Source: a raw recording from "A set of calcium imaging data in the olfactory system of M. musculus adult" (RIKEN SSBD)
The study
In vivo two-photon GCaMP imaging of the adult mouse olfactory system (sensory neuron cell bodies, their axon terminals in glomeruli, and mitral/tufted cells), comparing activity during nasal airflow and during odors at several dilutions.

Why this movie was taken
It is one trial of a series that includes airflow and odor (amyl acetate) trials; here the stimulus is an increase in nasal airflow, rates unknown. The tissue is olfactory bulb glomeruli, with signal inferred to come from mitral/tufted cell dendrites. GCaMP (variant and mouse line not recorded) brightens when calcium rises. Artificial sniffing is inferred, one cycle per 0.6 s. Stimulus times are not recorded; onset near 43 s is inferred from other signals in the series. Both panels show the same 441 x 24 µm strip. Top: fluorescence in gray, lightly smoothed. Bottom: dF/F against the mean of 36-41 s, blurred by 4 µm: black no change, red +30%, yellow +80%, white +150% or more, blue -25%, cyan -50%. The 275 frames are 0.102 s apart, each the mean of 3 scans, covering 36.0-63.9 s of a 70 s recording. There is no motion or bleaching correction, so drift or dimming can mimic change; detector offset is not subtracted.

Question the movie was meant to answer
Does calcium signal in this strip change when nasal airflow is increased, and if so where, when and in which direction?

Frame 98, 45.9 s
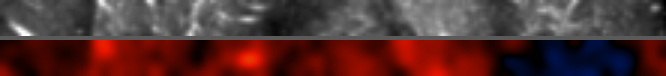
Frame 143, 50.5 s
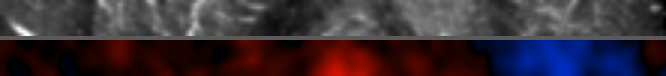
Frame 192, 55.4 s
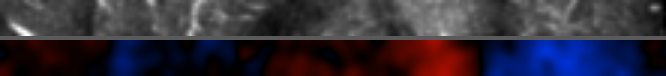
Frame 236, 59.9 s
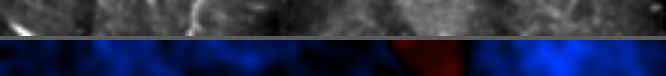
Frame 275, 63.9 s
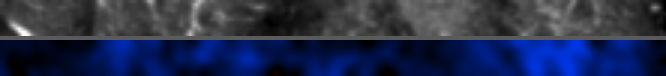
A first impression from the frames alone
One glomerulus reverses from brief excitation to long suppression while its neighbours stay excited. Seen: the branching-dendrite glomerulus joins the strip-wide gain at about 43.4 s, loses it within under 2 s (about three inferred sniffs), then stays below baseline to the end. From about 46 to 55 s the evenly bright glomerulus on one side is clearly raised and the thin strip of neuropil on the other is slightly raised or unchanged. This bordered, opposite-sign pattern is hard to get from dimming or uniform focus drift. Inference: recruited periglomerular/short-axon inhibition, or a loss of sensory drive specific to this receptor (adaptation, or washout of a background odorant by faster flow). The background does not predict a sign reversal within one glomerulus under airflow.

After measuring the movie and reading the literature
One glomerulus dims while neighbours brighten under airflow
In one trial with raised nasal airflow, one of six smell-processing regions in view brightened for about two seconds and then dimmed modestly below its resting level while the other five stayed above rest; the same region did this more strongly in one odor trial, so it is probably ordinary local suppression, whose cause was not tested.

First, what could not be tested: there is no second airflow trial, unstimulated trial, insensitive channel, input imaging or GABA block. The claim is one glomerulus, in one airflow trial and one odor trial of the same strip.

Raised airflow excites the whole strip at about 43.5 s. Of six glomerulus-like regions, one, with branching dendrites, then falls below rest: 15 of 15 sniff-length blocks between 46 and 55.2 s, 13 of them below its lowest resting block, and 417 of 420 pixels. The other five have none below rest. Its level goes from a +42% peak to -6, -12 and -14%, while the far-side strip is at +14, +9 and +3%.

The size is less secure than the sign. The glomerulus was already declining before the stimulus, and extending that trend leaves only -3 to -6%; the same treatment takes the evenly bright neighbour to about zero after 49 s. The difference from the far strip and left glomeruli survives. Frame registration and an assumed detector offset change little. Fine contrast in the glomerulus falls slightly, so minor defocus is not strictly excluded, though shifts are about 0.2 um. Smoothing and averaging can blur borders but not create the opposite sign; the short excerpt and its baseline window could exaggerate the loss.

The reader's span is too long. At 55.5-56.1 s most of the strip drops, probably at stimulus end, with L1 at -19% and the branching glomerulus at -31%. The deepest blue is largely this shared undershoot.

The amyl acetate trial repeats the sequence in the same glomerulus: +91%, then -22 to -27%, or -16 to -17% after detrending. It is therefore not peculiar to airflow. It is also less exclusive there, since region M, the border and the far strip dip too. After odor it recovers, after airflow it does not.

The cause is untested. The sniff rhythm persists during airflow (8.0 to 7.3%), so rhythmic drive is not abolished, but it weakens in odor (8.1 to 5.3%). I give inhibition about 50%. Reduced glutamate drive is a strong rival, since suppressed mitral/tufted calcium is nearly always matched by suppressed glutamate. Background-odor washout and slow spontaneous decline remain possible.

The nearest opened paper, PMC11908152, shows suppressed among excited mitral/tufted glomeruli for odors; clean-air suppression of tufted cells is also known. What is left is an airflow example in one trial, possibly already plotted in Iwata and colleagues 2017, the likely source, which could not be opened.

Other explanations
1) Reduced glutamate drive (presynaptic inhibition, sensory adaptation, depression): about 30% as main cause. For; every region's response decays and most undershoot after offset; weaker sniff rhythm in odor. Against: it crosses rest 1-2.3 s after onset while L1 stays above for 12 s; prompt recovery after odor. Not excluded.
2) Washout of a background odorant: about 8%. For: would dim one receptor type. Against: same in the odor trial, though that trial may include a flow change.
3) Slow spontaneous decline of this glomerulus: about 7% for the airflow loss. For: -0.54%/s before the stimulus; removing it halves the loss. Against: loss remains relative to the far strip; odor repeat with recovery.
4) Focus, drift, dimming or blood volume: about 5% for 46-55 s. For: fine contrast drops slightly; no insensitive channel. Against: shift about 0.2 um, registration changes nothing, pixel pattern r 0.98-0.99, opposite signs across roughly 20 um, recovery in odor. The fall after 55.5 s is less secure.

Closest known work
Nearest: PMC11908152 (opened in passages): two-photon mitral/tufted glomeruli in awake mice; some suppressed by odors including isoamyl acetate, suppression tracks excitation in others, attributed to interglomerular inhibition. Same: suppressed glomeruli among excited ones. Left as new: an airflow step rather than odor, and brief excitation before it, in one trial.
PMC8059884 (opened in passages): glutamate onto mitral/tufted dendrites; biphasic 3.5%, suppression 7.2% of glomerulus-odor pairs; suppressed calcium nearly always with suppressed glutamate. Differs: odor; supports the reduced-drive rival.
PMC6597857 (opened in passages): clean-air inhalation phasically suppresses 21 of 231 superficial tufted and 2 of 89 mitral cells. Differs: cells, slow single inhalations, no flow step.
PMC3027679 (opened in part): rat mitral/tufted units with deodorized air at three flow rates; 55.6% of patterns changed with higher flow, mean rate not significantly. Differs: spikes, no glomerular map.
PMC13116878 (opened in part): summarises Iwata 2017 (about 50% of glomeruli airflow-responsive at axons, 80% at mitral dendrites). Differs: no airflow-step time course.

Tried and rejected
Duplicate frames, saturation, lateral drift: not supported. One suppression lasting to 63.9 s: rejected, because the strip steps down together at 55.5-56 s. Complete loss of sensory drive: unlikely, sniff rhythm persists. Airflow-specific reversal: rejected, the odor trial shows it more strongly. Baseline-independence of the size: rejected, detrending halves it. First ROI set used a wrong column scale; replaced in a check. Sniff phase is used only relative to L1.
Processing: the files are 3-scan means, smoothed, converted to 8 bits and gamma-mapped; I averaged blocks of enlarged pixels and inverted the gamma. Averaging or smoothing can spread signal between neighbours, so it may blur the border and dilute a difference, but cannot by itself make a drop of opposite sign in 417/420 pixels. The dF/F reference (36-41 s) and the excerpt (28 s of 70 s) matter more: they hide any longer decline and the end of recovery.

